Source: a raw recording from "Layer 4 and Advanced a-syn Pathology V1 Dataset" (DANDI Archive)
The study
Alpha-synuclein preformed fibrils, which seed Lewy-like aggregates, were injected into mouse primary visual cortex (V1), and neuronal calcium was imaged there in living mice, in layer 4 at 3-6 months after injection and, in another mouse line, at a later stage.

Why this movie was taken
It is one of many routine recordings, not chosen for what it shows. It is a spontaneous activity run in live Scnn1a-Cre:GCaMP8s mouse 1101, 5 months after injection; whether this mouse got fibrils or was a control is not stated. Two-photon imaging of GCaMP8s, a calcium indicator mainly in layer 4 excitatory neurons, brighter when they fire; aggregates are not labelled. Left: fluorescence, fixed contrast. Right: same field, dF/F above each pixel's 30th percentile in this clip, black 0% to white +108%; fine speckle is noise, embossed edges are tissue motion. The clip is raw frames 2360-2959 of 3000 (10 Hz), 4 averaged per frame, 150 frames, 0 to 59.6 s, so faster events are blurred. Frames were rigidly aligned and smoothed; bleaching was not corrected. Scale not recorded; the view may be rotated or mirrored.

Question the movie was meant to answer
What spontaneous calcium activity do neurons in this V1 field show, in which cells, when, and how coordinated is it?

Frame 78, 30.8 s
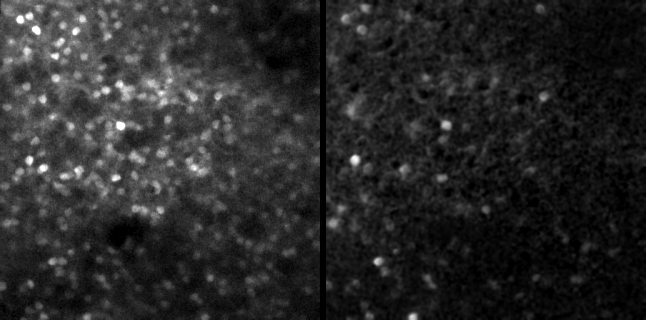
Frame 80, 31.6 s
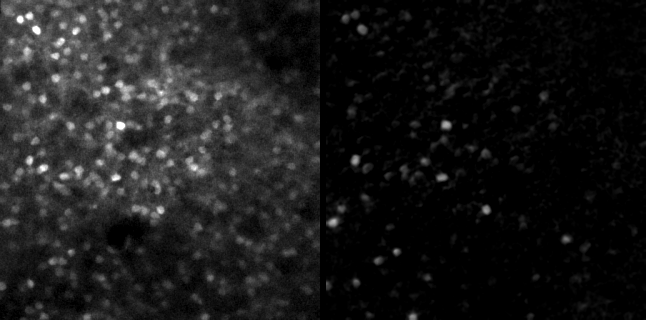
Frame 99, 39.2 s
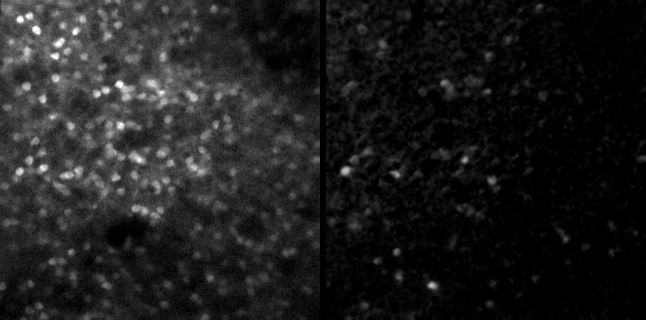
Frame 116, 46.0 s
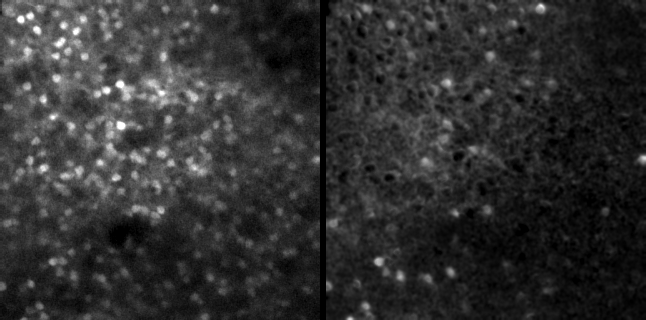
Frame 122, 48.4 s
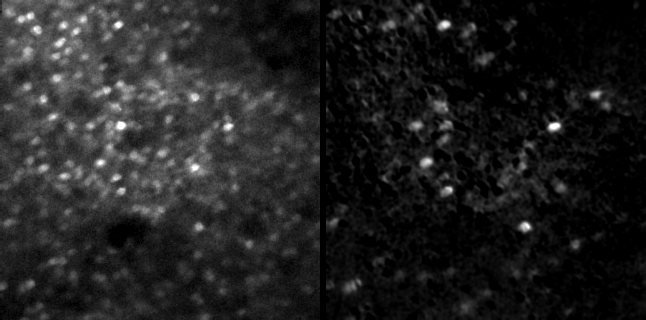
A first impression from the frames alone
The same few widely spaced cells appear to be engaged together twice, about 24 s apart. Seen by comparing the contact sheets: the edge soma and the mid-field soma that hold sustained signals from about 51-52 s to the end sit where two somata were bright together at 28.8-32.0 s. The third dense-band soma, clear at 54.4-57.6 s, matches one visible at 30.4-34.0 s, and a soma beyond the gap seen at 54.4 s matches one seen at 30.4-30.8 s. The notes treat these as separate episodes. Both are prolonged, not single flares, and most other strong cells differ between them. Inference: a small distributed ensemble with shared input or recurrent excitation could be re-entered. Average somatic correlation in the clip is near zero, so a repeated group would stand out. Alternatives: these may simply be very active cells, or a similar imaging depth in both periods may favour them.

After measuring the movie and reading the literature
Two distant brain cells brighten together three times
In one minute of imaging of a living mouse's visual cortex, two well-separated nerve cells out of 314 measured brightened slowly together three times, about 20 seconds apart; a third joined more weakly, a fourth is doubtful, and tissue movement in depth may contribute.

First, the limits. The tests that would settle cause - full 3000-frame recording, depth stack, running, pupil, tuning - could not be run, and some tests went against the reading. This is one pair among 314 cells, in three bouts of one clip.

What is seen: the four somata are the same cells each time. The edge and mid-field cells brighten three times, not two: weakly at 8-13 s, at 27-35 s, and from about 50 s to the end. At a 0.3 threshold, 3 of 314 cells (edge, mid-field, far) are raised in all three bouts. The third soma is display-clipped, but its unclipped edge shows the same bouts.

The pair is strongly coupled: r 0.92, at least 0.92 in each third, and 0.87 within 26-46 s alone. Shifted traces produce such a pair anywhere in 2% of shuffles.

Could the imaging or processing have produced it? Frame averaging hides lags below 0.4 s and cannot create separate bouts seconds long. Clipping distorts amplitude, but unclipped pixels keep r=0.90. The clip is a 60 s excerpt, so recurrence rate is unknown and the last bout is cut. Rigid alignment leaves depth movement uncorrected; this is the serious rival. Progressive removal of static-image components takes the pair from 0.94 to 0.57, with p rising to 0.046 before any allowance for selection. M also rises during the 46-49 s shift while E does not. Against it, subtracting what the most similar static images predict leaves 0.84-0.86, matched images differ two- to five-fold in brightness, and the main bouts lie in different planes. I put neural coupling of this pair at about 65%.

The claimed group is not established. The third soma keeps partial coupling (0.21-0.61 depending on method). The far soma keeps 0.16-0.56, and flares alone. A selected quadruple in shifted data is equally correlated, and cells tracking the pair for 46 s were not preferentially recruited in the held-out last bout (p=0.24). Shared input is inference; recurrent excitation has no support.

Distant co-varying pairs exceed chance by count in 3 of 4 other movies, with a clear strongest pair in 2, both this mouse; residual movement may contribute. The same cells were not found.

Nearest known work is PMC10781645, which reports ultraslow periodic activity in some visual cortex cells, perhaps following running. PMC8376248 establishes recurring layer 2/3 ensembles. What remains new is one layer 4 example. No source paper was found; injection status is unknown, so nothing here bears on pathology.

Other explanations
1. Focal-plane movement favouring these cells (about 25% as the main cause for E-M, higher for B). For: three static-image components explain 62-75% of the traces, against a median 49% of other active cells and 22% for shifted copies; nearest static images predict E and M at r 0.72-0.80, above the active-cell median of 0.51 though at or below its 95th percentile of 0.80-0.82; M's 47.6 s peak coincides with a shift. Those components may also hold weak neural activity, so removing 15 may over-correct. Against: matched static images differ in brightness, E 0.94 vs 0.39 and M 0.68 vs 0.24 (bout two), E 1.32 vs 0.24 and M 1.20 vs 0.32 (bout three); matching is imperfect (0.971 vs 0.981 within bout two; 0.963 for bout three). Bouts two and three are in different planes (0.950), so one favoured depth does not explain both; E rises at about 50.4 s, after the shift. Patch shape is stable. No depth stack exists to settle it.

2. Very active cells coinciding (about 10% for E-M; about half for B). For: B, M, E rank 2nd, 3rd, 4th of 314 by time above 0.4. Against: shifted traces give a pair this alike anywhere in 2% of 200 shuffles, but that null removes shared movement too and four real pairs reach this r.

3. Larger recurring ensemble (about 5-10%). For: 10 cells shared by bouts two and three at 0.2 vs 3.8 expected, p=0.002; 4 vs 1.35 at 0.3, p=0.037. Against: held-out test null.

4. Neuropil or field brightness (below 5%): local neuropil is nearly flat; removing global brightness leaves 0.94.

5. Fibril pathology: cannot be tested; injection status unknown.

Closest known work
Nearest: PMC10781645 (opened, passages), minute-scale sequences in entorhinal cortex. Same: a fraction of visual cortex cells had ultraslow periodic calcium activity, more synchronous than in parasubiculum, not organised into sequences, possibly reflecting running speed. Differs: GCaMP6m, wheel running, no fibrils. Left as new: only one example of a specific pair in a Scnn1a (mainly layer 4) field.

PMC8376248 (opened, passages). Same: spontaneous coactive groups in awake mouse visual cortex recur above shuffled data. Differs: layer 2/3, many repeats over weeks; here two or three cells, three bouts.

PMC8643497 (opened, passages). Same: fibril model, pairwise correlations. Differs: striatal injection, somatosensory layer 2/3; correlations raised during whisking, not in stationary epochs.

PMC4338011 (opened, passages): spontaneous V1 correlations rise under anaesthesia; state here is not given.

PMC9512619 (abstract only): fidget signals broadcast across visual areas. PMC7318612 (abstract only): axial motion artefacts in multiphoton imaging.

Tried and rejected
First registration script failed on a library argument, fixed in a check. Wider ensemble: rejected by held-out recruitment. Whole-field activation maps of bouts two and three: dF/F r 0.16 with the four cells, -0.016 without; the z-scored version has a negative null (observed -0.047 and -0.099 vs null about -0.25) and was not relied on. The four-cell p below 0.001 in a check does not allow for selection and was not used. An earlier ranking of E-M as first after regression applies only to filtered pairs on the lowest-third statistic; on overall r it is 13th of 46,886 with the same three components. Pairs above E-M before regression (cells at y,x 56,84; 120,167; 31,176) mostly share one event near 14-26 s. High pair r alone was not used: most top pairs in all movies share one long event. Matching fields across sessions failed.

